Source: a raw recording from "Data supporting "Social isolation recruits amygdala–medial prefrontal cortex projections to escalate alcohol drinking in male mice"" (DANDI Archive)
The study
The authors ask how social isolation and the pathway from basolateral amygdala (BLA) to medial prefrontal cortex affect alcohol drinking and neural responses to alcohol and social contact in male mice.

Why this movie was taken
It is one of many resident-intruder recordings, made before and after 14 days of isolation, with or without optogenetic stimulation of BLA terminals on counterbalanced days. Here mouse M1-2 (male C57BL/6J), after isolation and on a no-stimulation day, moves freely in its home cage with an unfamiliar juvenile, added roughly 80 s before the clip and present throughout. Prelimbic cortex is imaged by one-photon miniscope through a GRIN lens; GCaMP7f brightens when a neuron is active. BLA neurons were given Chrimson-tdTomato. Left: background-filtered fluorescence. Right: rise above each pixel's 25th percentile in this clip (a difference, not dF/F). The clip covers 0-59.7 s in 200 frames, about 0.3 s apart, each averaging three raw frames. Contrast is fixed; scale is not recorded; the view may be rotated or mirrored. Motion and bleaching were not corrected, so shifts can mimic signal changes. Behaviour is not shown and contact times are not stored. The excerpt was not chosen for its content and may be uneventful.

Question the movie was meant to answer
Does prefrontal activity change while an isolated mouse is with a juvenile, and if so where and when?

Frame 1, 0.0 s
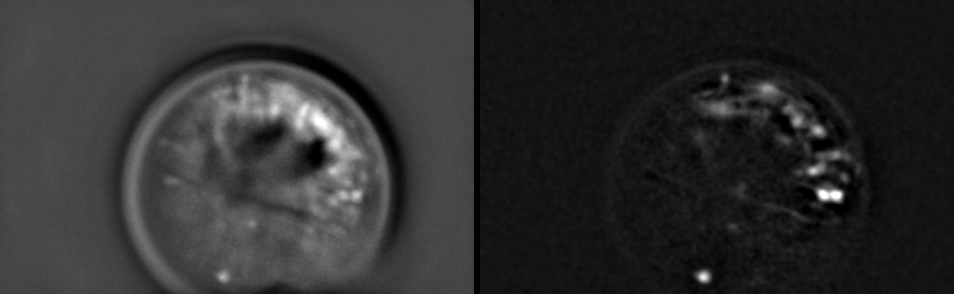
The prelimbic cortex, part of the medial prefrontal cortex, is being watched through a lens implanted in an isolated mouse that already has a juvenile in its cage. Its excitatory pyramidal neurons and local inhibitory interneurons integrate input from the thalamus, hippocampus and BLA, and in other studies subsets of prelimbic cells change firing during social approach. When a neuron spikes, calcium enters through voltage-gated channels and GCaMP7f brightens within a fraction of a second, then fades more slowly, so each flash probably reports a burst of spikes. BLA axons carrying Chrimson are not driven today, so the movie probes the circuit's own activity during the encounter.

Activity is already sparse and uneven. Two neighbouring cells near one lens edge stand far above their low levels for this clip, as does a solitary cell at a distant edge, while a chain of spots along the same side as the pair is moderately raised; most of the centre is near its low level. Dark branching lines are probably blood vessels, where haemoglobin absorbs light. One vessel also shows as a thin line in the difference view, so slight tissue displacement probably contributes to the weaker signals. The compact, bright cells are better candidates for real calcium events, but one frame cannot link them to social contact.

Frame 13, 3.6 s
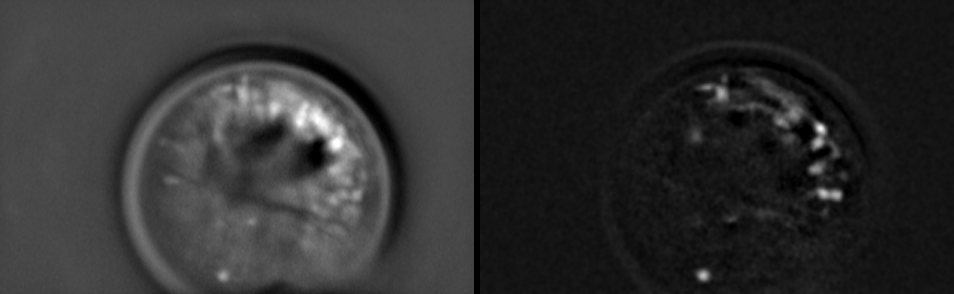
Activity passes between different prelimbic cells rather than rising across the whole field. The bright pair loses about half of its rise over the interval and the solitary cell about a quarter, so their bursts probably began before the clip. The pair's close neighbour brightens within the first 0.6 s, holds until about 1.2 s, then fades. From about 2.1-2.4 s two adjacent cells further along the same edge brighten, as does a spot at the far end of the chain; a faint, rounder signal appears nearer the centre at 3.0 s and weakens by 3.6 s.

The pair's smooth fall, with a half-time near 4 s, is far slower than the roughly 0.3 s reported for jGCaMP7f after brief stimuli in fly neurons (PMC10060165). Lessening spiking could stretch it, but so could slow calcium clearance after a large burst, and the indicator itself decays more slowly after spike trains (PMC12045362). Brightness alone therefore does not time the end of firing. The staggered onsets suggest that these cells receive partly separate inputs, with no clear wave travelling through them. By 3.6 s the lens rim itself has shifted, so the streaky late changes are doubtful; the cell-sized rises that began earlier are more credible. None can be tied to contact with the juvenile.

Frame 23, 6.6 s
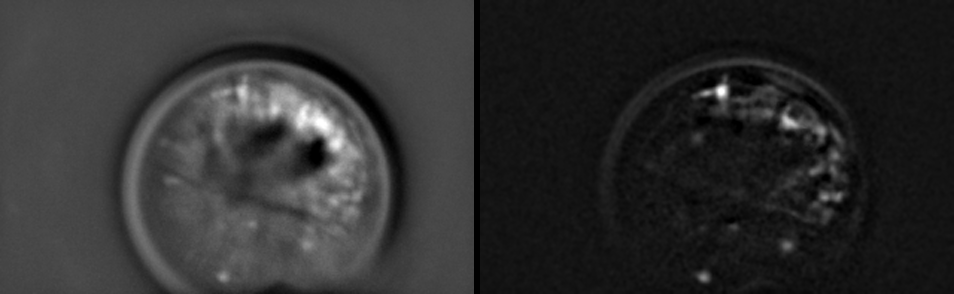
The active set of prelimbic cells keeps turning over, and two well-separated cells switch on together. The adjacent cells along the edge that were bright at 3.6 s fade gradually over the next 3 s, as firing slows, calcium is cleared, or both. Midway along the chain, a patch brightens by 4.2 s and condenses by about 5.1–5.7 s into one compact bright spot that is still present at 6.6 s. Its climb over more than a second suggests calcium added by repeated spikes, although overlapping out-of-focus cells may contribute.

The largest onset is at the chain's far end, where the cell that first rose near 2.4 s roughly doubles its signal from 6.0 to 6.6 s; the rise is far too large and local for the small rim shift at 6.6 s to explain. Within the same 0.3 s an isolated cell in the quieter half of the view, across the vessel, leaves its low level, and it strengthens by 6.6 s while its neighbours stay dim. Such matched timing across the field could reflect shared input or coincidence; the dim neighbours argue against a field-wide rise. Without behavioural timing, neither onset can be assigned to the juvenile.

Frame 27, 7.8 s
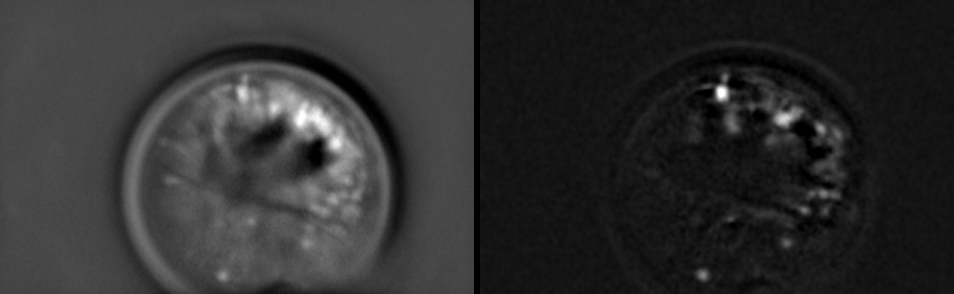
A few prelimbic cells stay active, while one recent responder begins to settle. The far-end cell of the chain remains the brightest, peaking near 7.2 s and beginning to fall by 7.8 s, so its rise lasts just over a second and probably reflects a burst of several spikes; the time since then is too short to show that firing continued. The compact spot midway along the chain also persists, and its signal begins to grow again by 7.5–7.8 s. The isolated cell across the vessel dims slightly after 6.6 s.

Just inward from the far-end cell, a soft, elongated signal appears at 7.5 s and strengthens by 7.8 s. It could be a neighbouring neuron or out-of-focus cells responding. It starts before the larger tissue shift at 7.8 s, and it is too large to come from that shift, since a similar displacement at 3.9 s produced nothing there, so calcium entry is likely. The shift does leave paired bright and dark patches along the chain and redraws vessel edges, and those are not evidence of recruitment or inhibition. Activity remains local, with no rise across the whole field.

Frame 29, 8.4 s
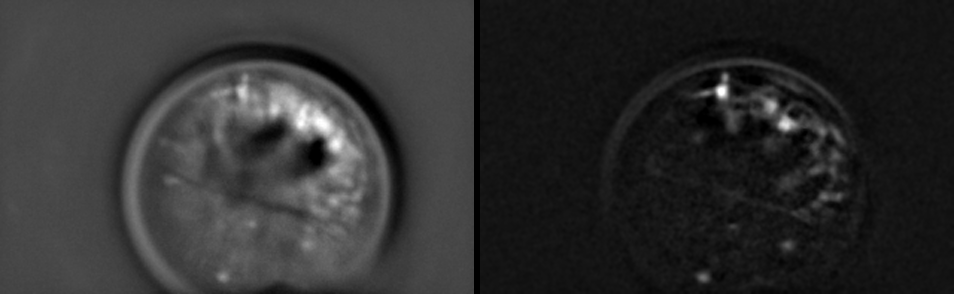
A further prelimbic cell is joining the active group, between the far-end cell and the one midway along the chain. Its signal is faint and diffuse at 8.1 s, when the vessel outlines are weak and the tissue is probably near its usual position, and becomes a compact spot by 8.4 s. The gradual start fits calcium building up over several spikes, although the lens rim shifts again at 8.4 s, so part of the sharpening may be bright tissue sliding into place.

The mid-chain site has grown by about half since 7.2 s, through shifts in opposite directions, which points to a fresh burst there; its brightest point now lies slightly inward, so an overlapping neighbour may be the one firing. The far-end cell eases but stays bright, as a large calcium rise would without further spikes. The elongated signal inward from it has lost nearly half of its peak in 0.6 s. That makes it a brief response, and it shows that fluorescence here can fall within about a second when calcium is cleared quickly. Across the vessel, the isolated cell changes little. Activity thus remains confined to a few cells, and its relation to the juvenile is unknown.

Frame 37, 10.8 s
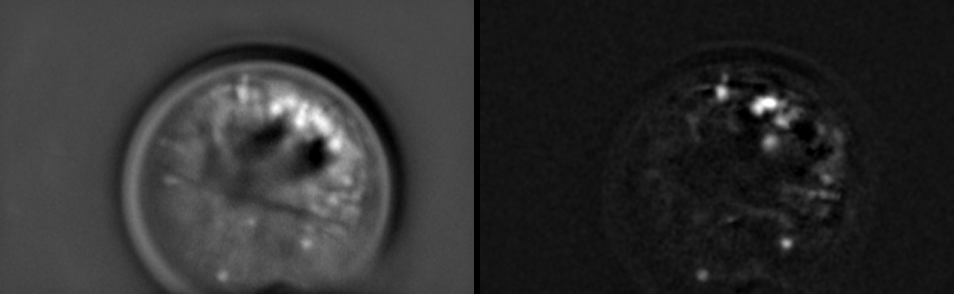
Prelimbic activity shifts to a new local group of cells. The suspected recruit between the far-end and mid-chain cells is now convincing: it brightens steadily from 8.7 to 9.9 s while the rim stays nearly still, so displacement is an unlikely cause. A second lobe grows beside it from 9.3 s, probably a neighbouring neuron, and both remain bright at 10.8 s. A climb lasting over a second suggests calcium accumulating across repeated spikes.

Just inward, a rounder, softer cell rises from 8.7 s to a plateau by about 10.5 s; its blur suggests it lies out of focus. Overlapping rises could reflect shared input or local excitation. Meanwhile the far-end and mid-chain cells dim gradually, probably as firing slows, though inhibition cannot be shown.

Across the vessel, the isolated cell brightens again by 9.9 s, suggesting renewed firing. The rim shift at 10.5–10.8 s makes the late dark patches and streaks doubtful. No link to the juvenile can be drawn.

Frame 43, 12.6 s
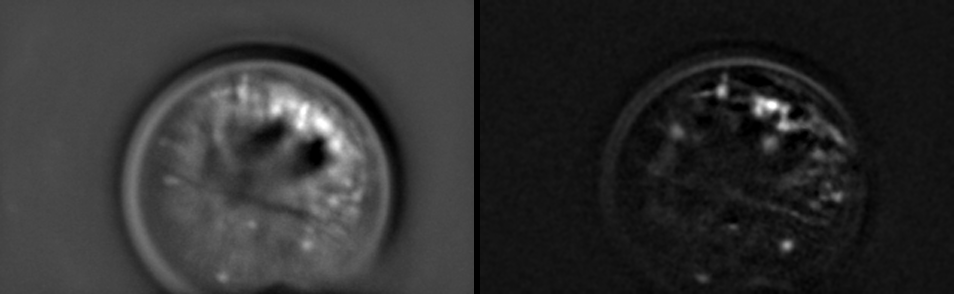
The recently recruited prelimbic group begins to ease, while a new responder appears on the far side of the field. The two-lobed pair is still bright at 12.0 s, having lost about a quarter of its 10.2 s peak. A fall that slow is what calcium clearance gives in other cells of this clip, so it neither requires nor excludes continued spiking. The softer inward cell and the far-end cell dim gradually, although tissue movement at 12.3–12.6 s exaggerates the final drop. The isolated cell across the vessel peaks near 11.7–12.0 s, later than the pair, so its activity is not following theirs. One of the two cells that opened the clip also brightens again at 12.0 s while its partner stays low, so they are not locked together.

At 12.6 s a compact, cell-sized signal emerges in the previously quiet region opposite the chain, with a more diffuse patch beside it. The tissue was similarly displaced at 12.3 s, when this spot was barely visible, which favours new calcium entry over movement. The sharpened streaks along the chain and vessel are probably displacement.

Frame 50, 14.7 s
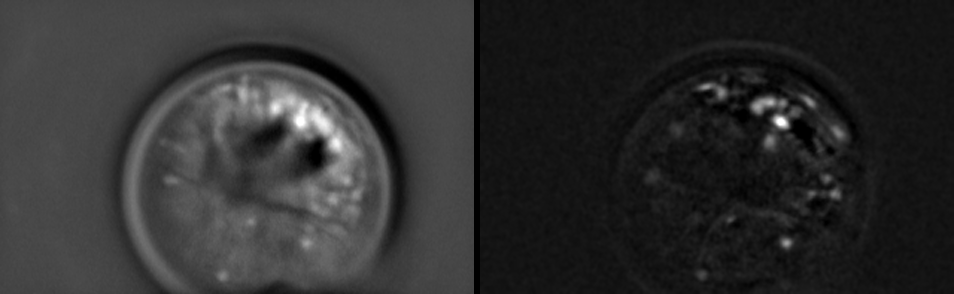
Prelimbic activity strengthens again at the mid-chain site. Beside the two-lobed group, on the side nearer the soft inward cell, one neuron becomes the strongest responder. It lies where the mid-chain signal grew at 8.4 s, so it is probably the same cell firing again rather than a new recruit. It is moderately bright through 13.2 s, then compact and clearly brighter from 13.8 to 14.4 s while the rim lies near its usual position, so renewed spiking is more likely than displacement. The two-lobed group dims partly over the same time. This opposite change suggests separate drive; inhibition between them is possible but untested. The soft cell and the isolated cell across the vessel persist.

The responder opposite the chain peaks by 12.6–12.9 s and loses nearly half its signal by 14.4 s in a smooth decline, as expected after one brief burst. The diffuse patch near it becomes a faint, rounded spot by 13.8 s and remains, perhaps an out-of-focus neuron. At the lens edge beyond the active neuron, an elongated signal has been climbing steadily since about 12.6 s through shifts in both directions, probably another neuron becoming active. The vessel streaks almost vanish when the rim realigns, supporting displacement as their cause; the dark patches at 14.7 s follow another shift.

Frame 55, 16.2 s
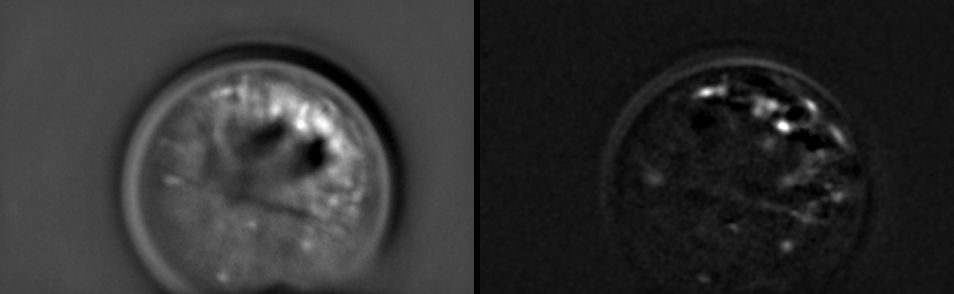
The most active prelimbic neuron reaches its peak while some of its neighbours wind down. It stays compact and bright throughout, including at 15.3 s when the rim lies near its usual position. The two-lobed group is still clearly raised at 15.3 s and weakens modestly by 16.2 s. The isolated cell across the vessel loses about a third of its signal, as spiking slows and calcium is cleared. The soft inward cell also looks dimmer, but it does so as the tissue moves, so the size of its fall is uncertain.

At the lens edge beyond the strong neuron, the elongated signal keeps climbing to become one of the brighter sources, and a second one further along the edge rises beside it. The first climbs steadily for more than three seconds without following the displacement, so it probably reports a neuron, seen obliquely or out of focus, in which spikes add calcium faster than it is cleared.

Between the chain and the vessel, a diffuse patch strengthens as the tissue shifts from 15.6 s. The same patch appeared with the same displacement at 12.6 s, so it is probably not activity. The dark pockets and the re-emerging vessel line are displacement rather than inhibition. Activity remains confined to local groups, with no sign of a field-wide response.

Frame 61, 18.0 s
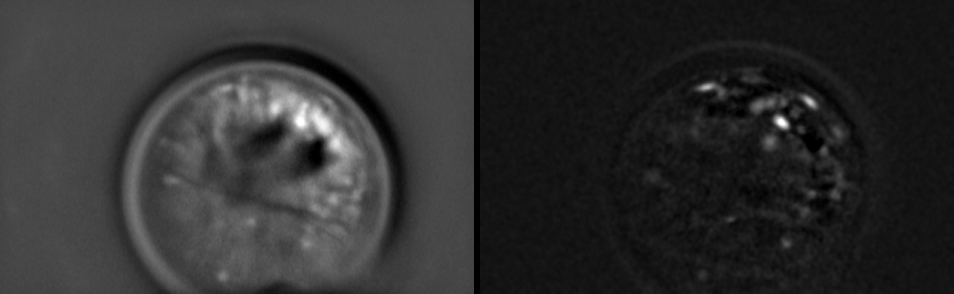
The strongest prelimbic neuron keeps firing while most of its neighbours wind down. It remains compact and bright throughout, including at 17.4 s when the rim is near its usual position, and has lost only about a tenth of its signal since 15.3 s. An ordinary decline in this clip would have removed about a third over that time, so continuing spikes probably keep resupplying its calcium. The elongated signal at the lens edge levels off near 17 s after several seconds of climbing, probably as its spiking slows.

The softer inward cell looks clearer by 17.1 s, but its brightness changes with tissue position through this stretch: it drops while the tissue is displaced and returns to its earlier level when the tissue realigns. The change therefore gives no good evidence of renewed firing.

The two-lobed group beside them dims gradually, so these neighbours still follow separate time courses. Reduced excitation could explain its decline as well as local inhibition could. The isolated cell across the vessel stays weakly raised. The diffuse patch between the chain and vessel disappears with the vessel line by 17.4 s. Nothing suggests a field-wide response, and no link to the juvenile can be made.

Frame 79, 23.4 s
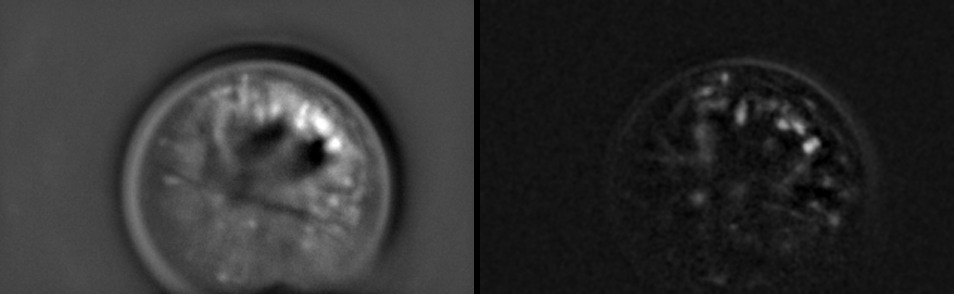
Firing in the prelimbic chain moves from cell to cell along the lens edge. The neuron that had been strongest dims after 18.9 s, probably as spiking slows and calcium is cleared. Its next neighbour peaks near 20 s and then weakens, while a third cell further along is evident by 20.7 s and grows to be the brightest by 22.5–23.4 s. The rim is similarly placed at 19.8 s, when this third cell is not yet bright, so displacement alone is unlikely. Three ordered onsets hint at a local sequence, but staggered separate inputs would look the same.

Away from this trio, a soft round signal appears at 18.6 s at the site that flashed at 7.5 s, probably an out-of-focus neuron, and a more compact, elongated cell beside it rises as it fades. The two-lobed group, soft inward cell and isolated cell across the vessel all subside.

In the quieter region, two soft sources, one beside the vessel and one between it and the elongated cell, leave their low levels together at about 22.2 s, peak near 22.8–23.1 s and then ease. Their smooth course does not follow the tissue shifts, so weak activity with shared timing is likely; the fine streaks around them remain doubtful. No link to the juvenile can be drawn.

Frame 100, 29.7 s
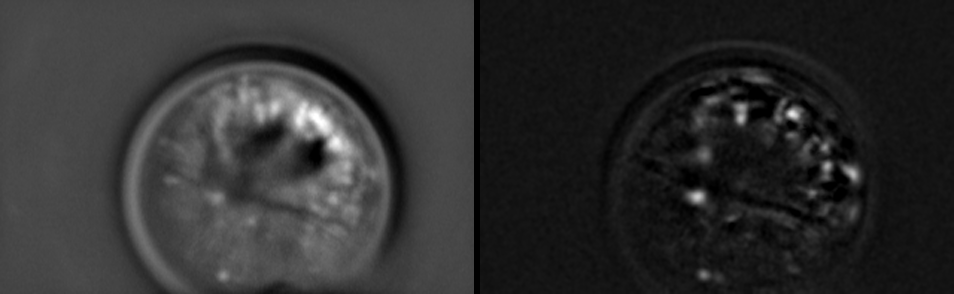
Prelimbic activity spreads within the chain and appears again at widely separated sites. The third cell fades slowly from its peak near 23 s. Between the first and middle cells of that trio, close to the mid-chain spot seen at 5–6 s, a patch emerges from about 23 s and peaks near 26.4–27.6 s while the middle cell merely stops declining. The patch is offset from the middle cell by about a cell's width, so another cell has probably joined. Activity thus does not simply run one way along the chain, which fits partly separate inputs better than a fixed sequence.

In the quieter region, the solitary cell near the opposite lens edge, bright when the clip opened, fires again at about 25 s, including at 26.4 s when the rim is nearly aligned. The source beside the vessel and its softer partner, which rose together at 22.2 s, are near their low level at 27.6 s, then climb together from 28.2 s to a stronger peak by 29.4 s. Two joint rises make shared input more plausible than chance. An edge cell beyond the trio starts near 26.4 s and strengthens by 28.8 s. These signals survive differently directed tissue shifts, so real calcium entry is likely.

The dark vessel and mottled edge at 29.7 s are probably displacement. The juvenile's role remains unknown.

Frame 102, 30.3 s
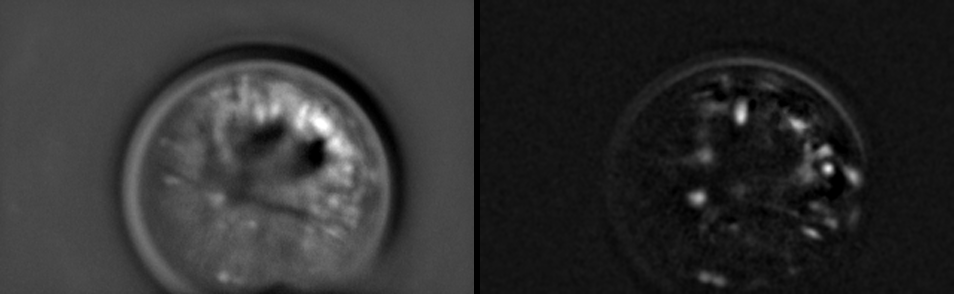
Several prelimbic cells become active almost together as the tissue moves back. Within the chain, a compact round cell near the edge doubles its signal between 29.4 and 30.3 s, and where the vessel meets the chain another cell climbs from its low level over the same time. Both rises are too large for the small displacement, so they probably report fresh bursts; their matched timing could reflect shared input or coincidence. The elongated cell stays bright, and its apparent sharpening is mostly realignment.

The cells recruited over the previous seconds remain active. The cell beside the vessel is slightly below its 29.4 s level, while the dark vessel line beside it almost vanishes by 30.0 s, so its signal does not depend on that displacement. The cell near the opposite lens edge also persists, and a spot next to it strengthens at 30.0 s and holds, probably a neighbour starting to fire.

A diffuse glow inward from the round cell appears mainly at 30.3 s, when the rim has shifted the other way, so activity there is unproven. The dark pocket beside it is not evidence of inhibition.

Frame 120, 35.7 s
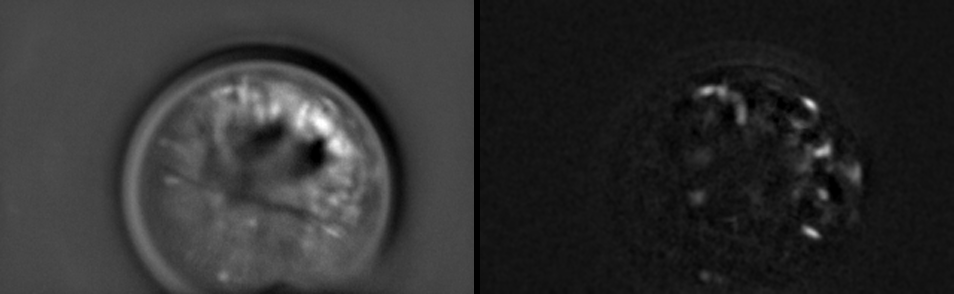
The prelimbic cells that dominated at 30 s wind down while a different set along the chain takes over. The cell beside the vessel, the pair near the opposite lens edge and the elongated cell fade gradually over about 5 s, and the compact round cell is faint by 33.9 s. Such slow declines fit slow clearance of calcium after bursts, with or without some tapering spikes. The round cell's immediate neighbour does the opposite, climbing to a peak near 32 s before it too declines, so adjacent cells again appear to be driven separately.

The cell where the vessel meets the chain keeps climbing to a peak near 33 s and is still clearly raised at 35.7 s. Beyond the round cell, one of the two cells that opened the clip fires again at about 32.4 s while its former partner stays silent, so their earlier pairing was not fixed. The elongated edge signal first seen near 13–18 s rises a second time from about 31 s and is still strong at 35.7 s, when the rim is nearly realigned. Its slow climb again suggests repeated spikes. The diffuse inward glow persists to 34.8 s but weakens with realignment, leaving its origin unresolved. No link to the juvenile can be drawn.

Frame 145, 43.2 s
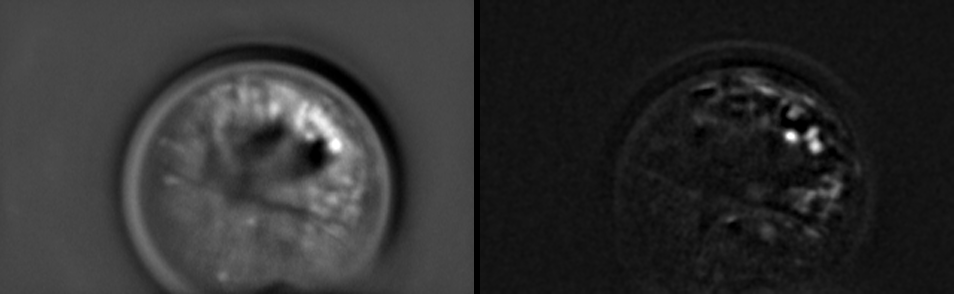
Two adjacent prelimbic cells in the chain now produce one of the strongest responses of the clip. They are weak at 36.9 s but intensely bright by 38.1 s, well above their neighbours, one leading the other by about 0.3 s. The leading cell is already falling from about 39.5 s and has lost nearly half its signal by 43.2 s, and its partner follows within about a second. That course fits a strong burst lasting two seconds or so and then slow calcium clearance; the long bright look arises partly because both exceed the display range. Their near-joint onset suggests shared input or mutual excitation, although two parts of one neuron are possible. The dark halo around them is probably from background filtering, not inhibition.

Other cells are driven at different moments: the far-end cell fires again by about 36 s, and one of the two cells that opened the clip at 38.4–38.7 s. A cell just inward of the pair, faint at 42.0 s, becomes compact and bright by 43.2 s, about five seconds after the pair's onset, though the tissue also shifts then and its full size is uncertain. The redrawn vessel and mottled patches are probably displacement. Meanwhile, the cell where vessel meets chain and the edge signals fade gradually. The juvenile's role remains unknown.

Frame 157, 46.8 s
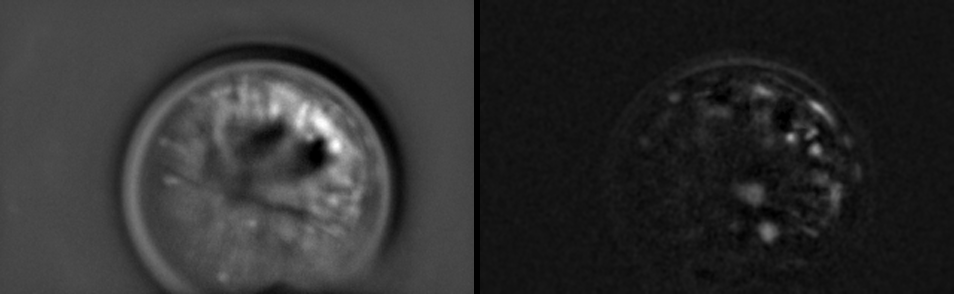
Prelimbic activity moves away from the chain's dominant trio toward two soft, rounded sources near the vessel. The adjacent pair and the cell just inward all dim gradually by 46.8 s, as firing stops or tapers and calcium is cleared. The inward cell stays bright from 43.8 to 45.0 s, when the rim is nearly still, so its earlier rise was real. It began when the pair had already been falling for over two seconds, so the two responses are ordered in time. That order may mean a local handover or separate inputs, and the parallel fading that follows does not help, because slow declines are common to most cells here.

One soft source lies beside the vessel and the other across it. Both are faint at 45.0 s, clearer by 45.6 s and strongest at 46.8 s. They remain detectable at 46.2 s despite an opposite tissue shift, which favours calcium entry, probably in out-of-focus neurons. Their similar onset allows shared input but does not prove it.

An elongated edge signal also holds through the still period, so firing is plausible there. A second, rim-parallel streak strengthens mostly as the tissue moves and is less secure. The juvenile's role remains unknown.

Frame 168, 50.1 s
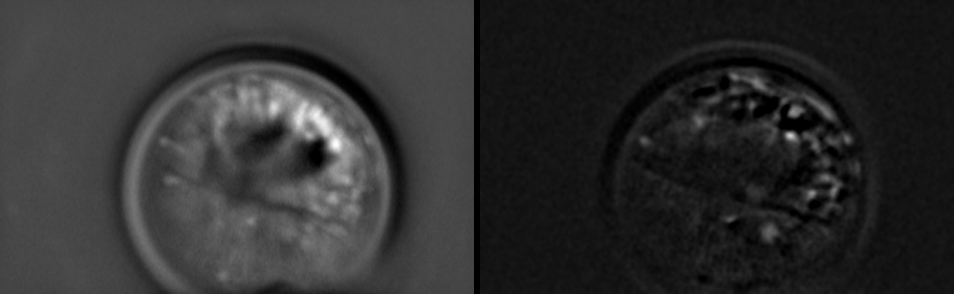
Prelimbic activity becomes scattered again, as new cells start up at separate sites while the soft sources near the vessel peak by about 47.7 s and then decline. A solitary cell near the lens edge opposite the chain is barely raised at 46.8 s, clear by 48.0 s and bright through 49.5 s. A compact cell at the upper rim and another beyond the trio emerge over the same second or so. All three are bright at 48.9 s, when the rim lies much as it did at 46.8 s, so calcium entry is more likely than displacement. Their similar timing could reflect shared input or coincidence.

Within the trio, the middle cell strengthens by 48.0–48.6 s while the inward one weakens by 48.9 s, again suggesting partly separate drive. Of the soft sources, the one nearer the chain fades further than its partner across the vessel, so any shared input did not keep them matched.

A larger shift at 50.1 s produces the dark pockets, vessel line and apparent re-brightening of the inward cell; these show neither inhibition nor renewed firing. The juvenile's role remains unknown.

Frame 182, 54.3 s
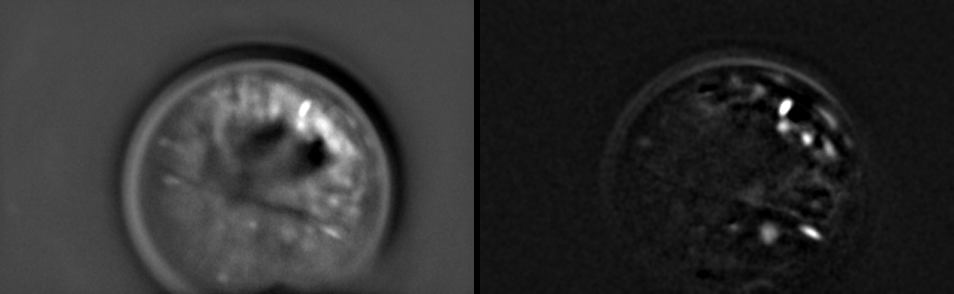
Several neighbouring prelimbic cells in the chain become active together, led by one of the strongest responders of the clip. This neuron is weak at 50.7 s, clear by 51.6 s, and climbs until about 53.7 s, probably as repeated spikes add calcium faster than it is cleared. It is absent at 50.1 s but strong at 52.8 s with the rim similarly placed, and stays bright through the opposite shift at 54.3 s, so displacement cannot explain it.

The softer cell beside it lies where the strong neuron of 13.8–18.9 s was, so it is probably that cell firing again. It starts at about the same time, reaches its level by 51.9 s and holds, while two cells further along strengthen from about 52.2 s. Their overlapping but unequal rises fit shared input of different strengths or local excitation.

Other known sites are reused. The cell opposite the chain that fired at 12.6 s brightens again at 50.4–51.0 s and fades within about two seconds. Across the vessel, the elongated cell where it meets the chain, last active near 33 s, climbs from 52.8 s and is intense by 54.3 s, and the soft source on that side rises again from about 53.4 s. Recruitment therefore remains selective. Its relation to the juvenile is unknown.

